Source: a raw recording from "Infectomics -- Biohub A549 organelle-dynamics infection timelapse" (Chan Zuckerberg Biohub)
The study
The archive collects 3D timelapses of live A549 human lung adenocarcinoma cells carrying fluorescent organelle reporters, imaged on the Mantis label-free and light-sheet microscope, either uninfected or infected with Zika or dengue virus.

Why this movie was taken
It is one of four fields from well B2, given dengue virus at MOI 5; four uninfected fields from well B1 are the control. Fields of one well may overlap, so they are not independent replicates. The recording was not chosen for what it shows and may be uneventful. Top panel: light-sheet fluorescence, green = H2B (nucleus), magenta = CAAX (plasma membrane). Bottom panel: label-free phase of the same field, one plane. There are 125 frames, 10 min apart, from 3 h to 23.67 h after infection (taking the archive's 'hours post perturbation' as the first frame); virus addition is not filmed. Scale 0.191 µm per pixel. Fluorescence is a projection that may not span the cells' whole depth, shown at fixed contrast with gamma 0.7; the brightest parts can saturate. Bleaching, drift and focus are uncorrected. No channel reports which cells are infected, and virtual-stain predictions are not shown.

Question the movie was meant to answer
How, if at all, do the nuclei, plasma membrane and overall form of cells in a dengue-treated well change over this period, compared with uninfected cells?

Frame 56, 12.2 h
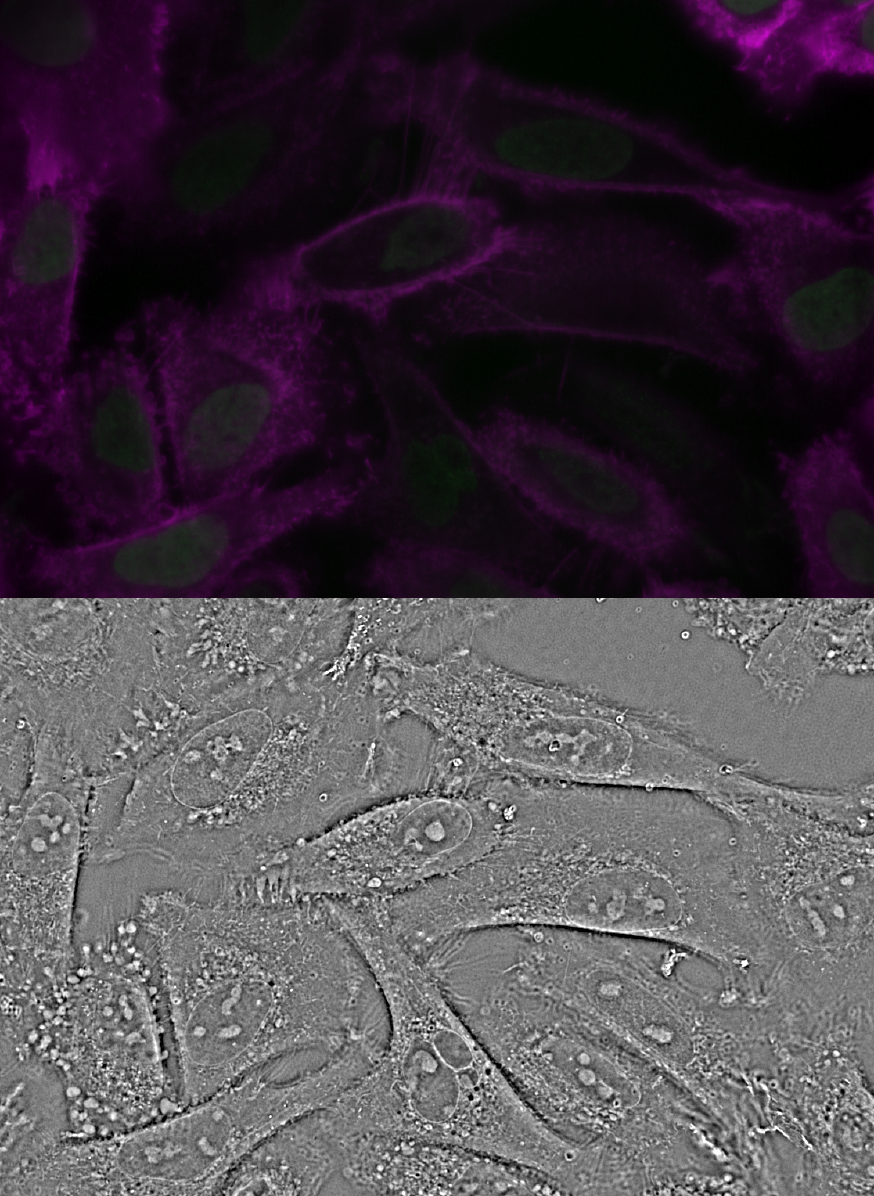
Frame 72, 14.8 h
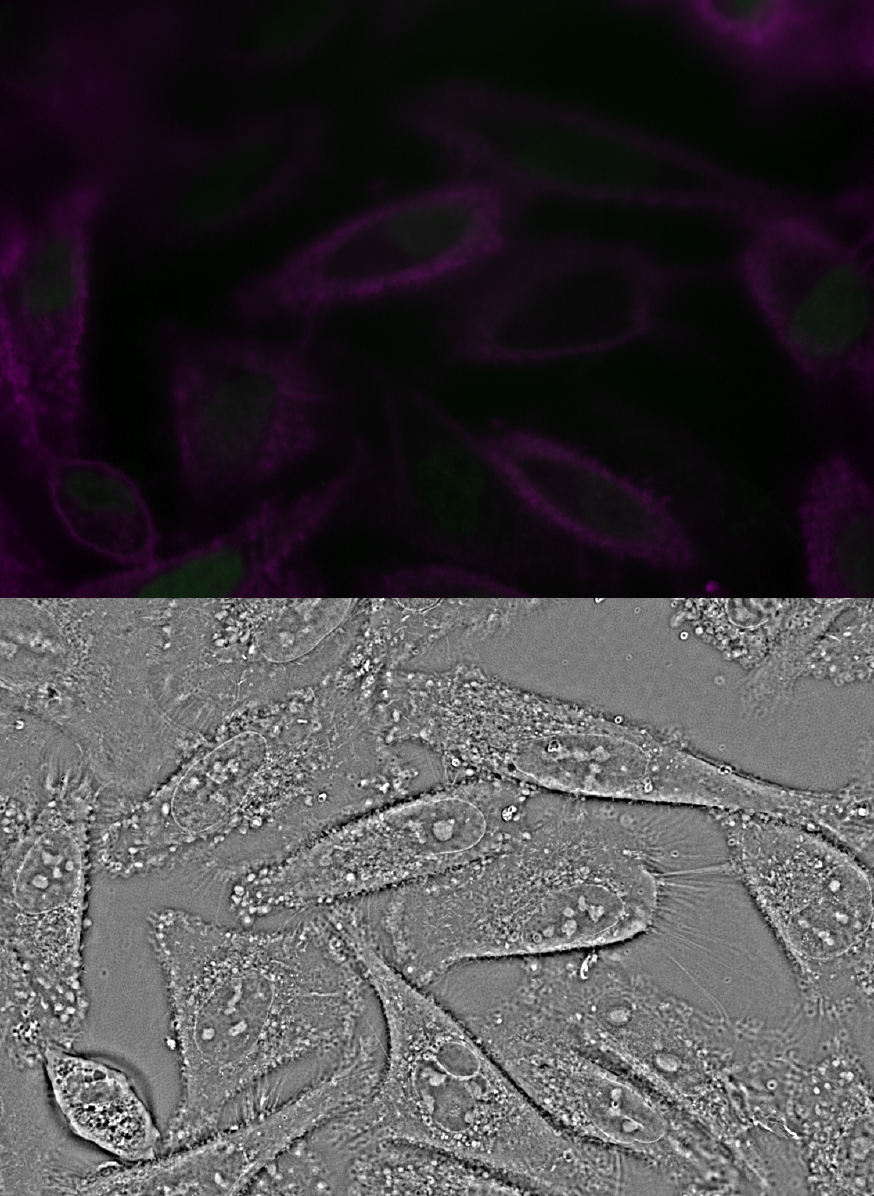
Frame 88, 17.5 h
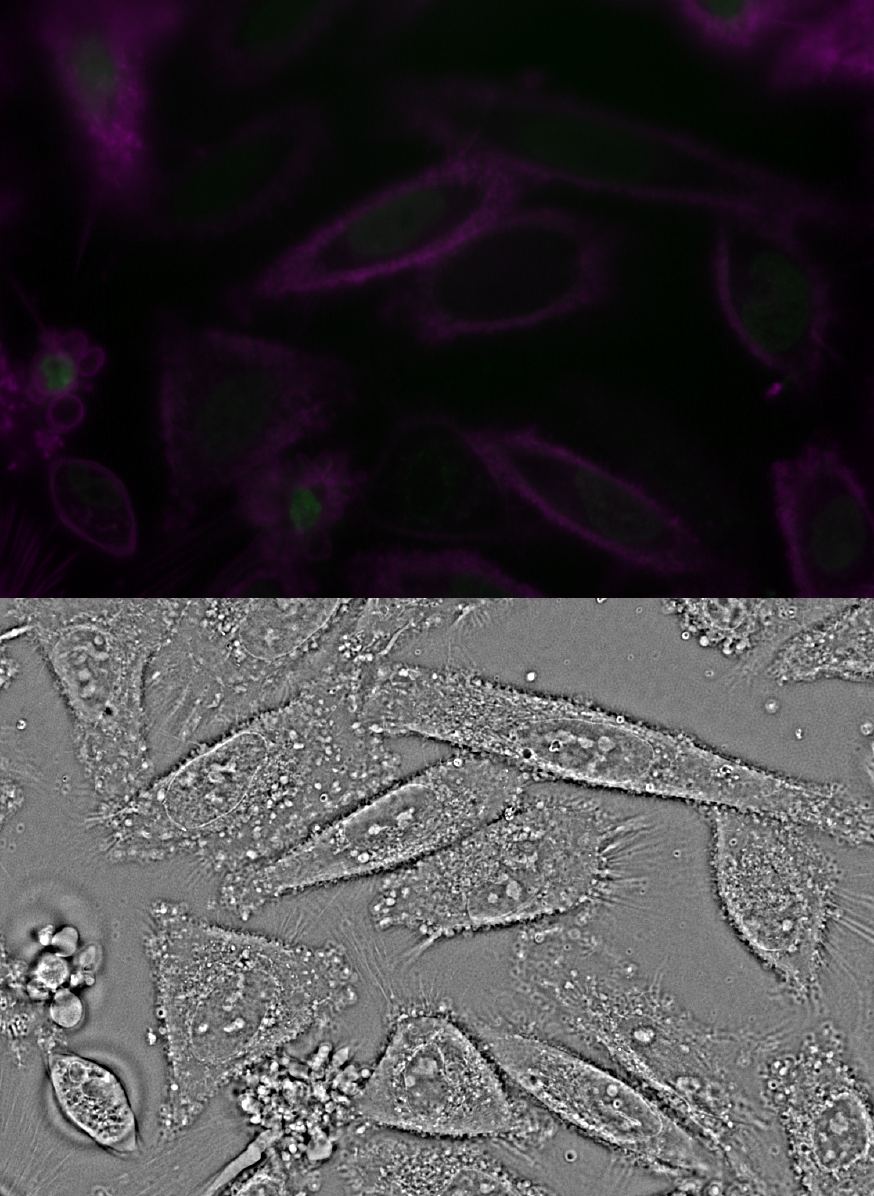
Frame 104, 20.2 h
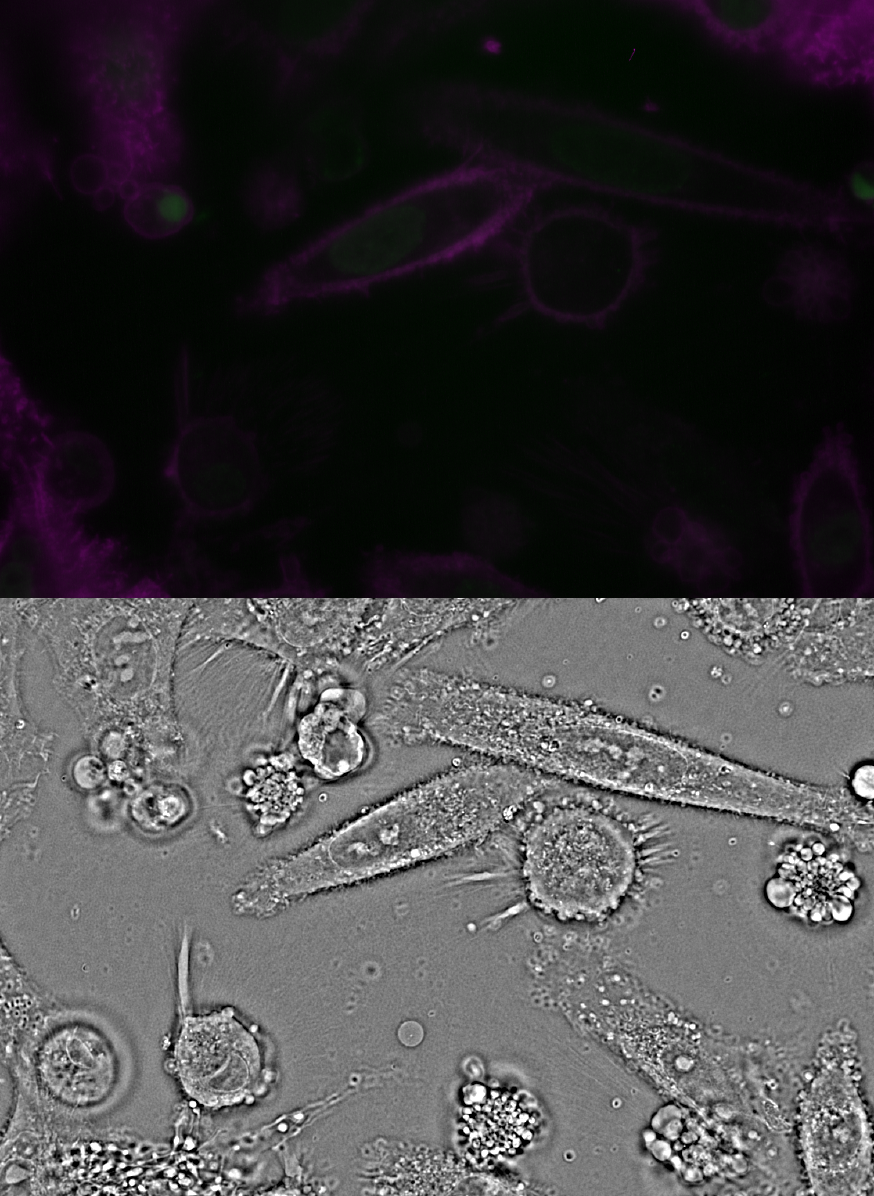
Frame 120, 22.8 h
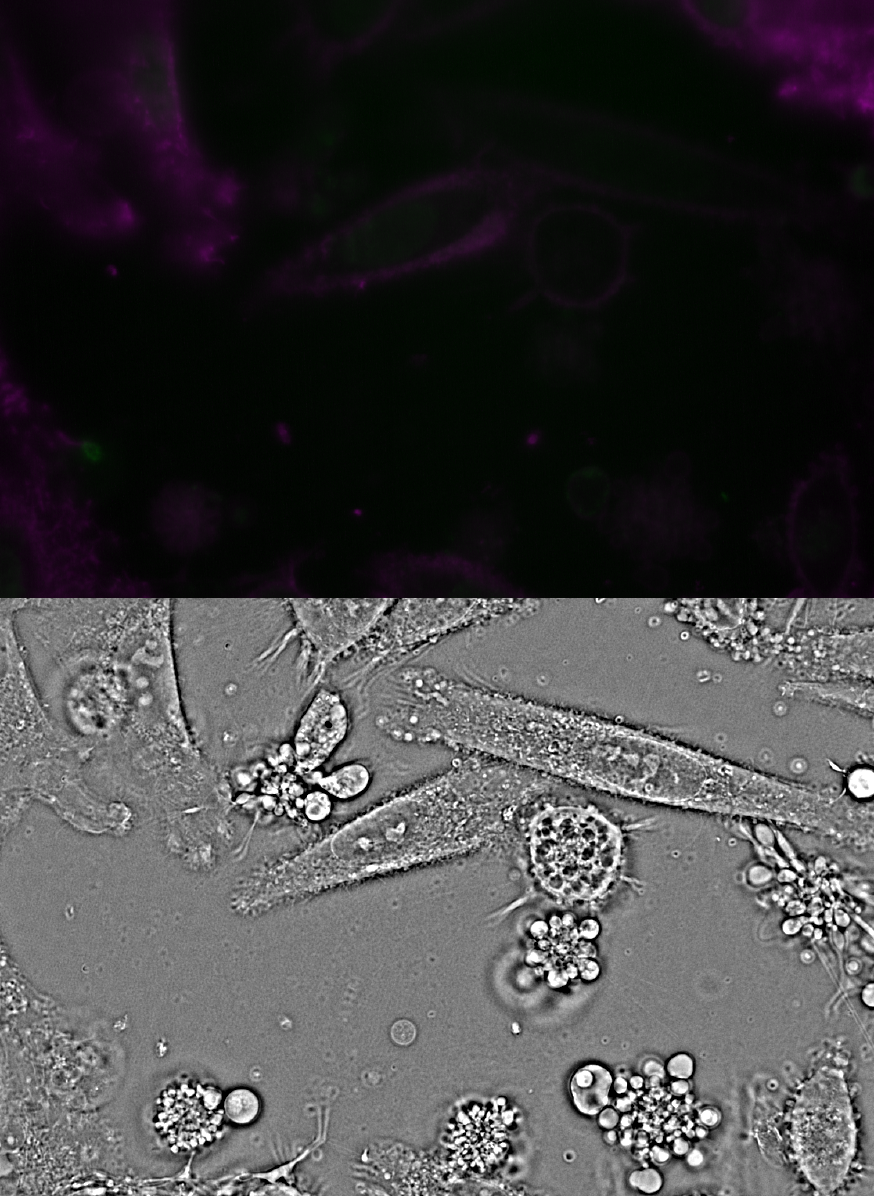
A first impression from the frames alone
The lower sister blebs violently, then settles into a smooth, vacuolated body for hours, while its sister dies by rapid blebbing. Seen: the lower sister's edge beads from about 10.8 h. It throws out finger-like projections near 13.0 h and large blebs at 13.5 h. It then becomes a smooth, lemon-shaped, coarsely granular body by 14.2-14.8 h and holds that form until about 18.3 h before rounding. Its H2B becomes patchy and dim but does not collapse into a bright ball. The probable sister collapses into bleb clusters at 17.3 h with condensed H2B that fragments. Inference: cells from one mitosis can take two death routes. A blebbing phase that stops and leaves a closed CAAX outline is not the usual apoptotic order. Paraptosis-like vacuolation, stalled apoptosis or ATP depletion are possible; none is shown.

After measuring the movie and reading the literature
One sister cell fades smoothly, the other bursts
In the one pair of sister cells followed in a dengue-treated dish, one blebbed and then became a smooth, fading ball over hours while the other collapsed into a bleb cluster within ten minutes; a similar slow course was seen in one cell of an uninfected dish, so the slow form is probably not specific to dengue.

What cannot be tested comes first: this recording has no caspase, membrane-integrity, ER or infection signal, so the death route and its cause remain inference. The finding rests on one sister pair.

The movie opens on a cell finishing division, and its two daughter nuclei can be followed without a swap. The lower daughter beads along its edge at 11.2-11.8 h, draws in with finger-like projections at 12.8-13.0 h and blebs strongly at 13.2-13.5 h. From about 15 h it is a smooth, pointed, granular body within one closed CAAX outline. It keeps that form to 19.2 h, becomes a disc by 20 h and loses contrast near 21.5 h. Its projected nucleus shrinks to 34% while dimming. Dimming itself is weak evidence: a neighbour that was still spread, and died only later, lost more of its mean signal. The upper daughter is intact at 17.2 h and a bleb cluster with bright, uneven H2B at 17.3 h. The observation therefore holds.

Could processing have made it? The change from blebs to a smooth edge appears in both the single phase plane and the separate fluorescence projection, so probably not. The later fading could be partly the cell leaving the focal plane or the projected depth, and bleaching is uncorrected.

The form is less special than proposed. Published label-free phase work already contrasts the apoptotic 'dance of death' with lytic death by blebs, swelling and rupture, and notes necrosis after apoptosis. In the movies opened, one cell in each of 3 of 5 shows a bleb stage followed by a smooth body: two dengue fields and one uninfected field. They are not identical. One dengue case ends as a dense ball, and the control cell sheds its small blebs only by 20-21 h and keeps its rim to the end. A single control cell is enough to make a dengue-only cause unlikely, not to name another. I favour slow lytic death (about 50%), with apoptosis passing into secondary necrosis next (about 27%), since a compact green spot late in the movie may be condensed chromatin.

The upper sister's explosive clusters were seen by eye in 4 of 4 dengue and 0 of 2 control fields, but this is one well against one, on sampled frames. An automatic contrast measure did not separate the wells. I treat it as a lead.

Sister death times correlate only partly in drug-treated leukaemia cells (r = 0.54), so a discordant pair is unsurprising. What remains new is that single pair. Blind scoring of many pairs with death and infection markers would decide more.

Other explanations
1. Apoptosis followed by secondary necrosis (about 27%). For: blebbing first, nuclear shrinkage, late swelling, possibly the green spot at 114-125. Against: no bright condensation or fragmentation in the frames viewed, unlike the sister in the same movie.
2. Detachment, the cell rounding and lifting rather than lysing (about 12%). For: smooth rim, focus-dependent fading, a jump of some 46 px between frames 96 and 100. Against: H2B small and dim for hours, no re-spreading.
3. Paraptosis-like or virus-driven vacuolar death (about 8%). For: dark and bright granules in phase, uncondensed dim H2B. Against: a similar course in an uninfected cell (n = 1); no ER or infection marker.
4. Pure focus or projection artefact (about 3% for the change of form). The single phase plane and the separate CAAX projection both show blebs, then a smooth edge. The later fading and H2B loss could partly be produced by it.
5. Mistaken sisters: not supported by the tracking.

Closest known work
Nearest: PMC6994697 (opened, passages read): label-free quantitative phase time-lapse of prostate lines separates apoptotic 'dance of death' from lytic death with persisting large or multiple small blebs, swelling and rupture, and notes secondary necrosis after apoptosis. Same: both forms coexist. Differs: no sisters, no virus, not A549, and its lytic cells stay adherent, whereas this one rounds.
PMC6303304 (opened, passages read): leukaemia sisters under vincristine, times to death correlated (r = 0.54). Differs: it concerns timing, not form.
PMC9640912 (opened by keyword): dengue ER reporter; no match for death, bleb, rounding or apopto.
Search openings only, not opened: PMC4116530 (measles, lung cancer cells, apoptosis to necrosis), PMC12384366 (HeLa, label-free apoptosis versus necrosis), PMC3966871 (A549 with dengue, proteomics).
Left as new: only that one tracked sister pair in a dengue-treated well differed in form.

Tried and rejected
Went against or did not help: (1) high-contrast phase area as a proxy for bleb clusters did not separate wells (frame 125: dengue 13.3-23.4%, control 13.7-17.6%); it also scores live beaded cells, and it does not support the visual difference. (2) CAAX rim/interior ratio did not separate blebbing from smooth stages. (3) H2B loss as proof of chromatin leakage: rejected, since a spread neighbour dimmed as much. (4) Repeats are similar, not identical. (5) Searches gave no sister pairs with different death forms under virus. Not done: blind scoring of other sister pairs, frame-by-frame event counts, the fourth control field, raw stacks.

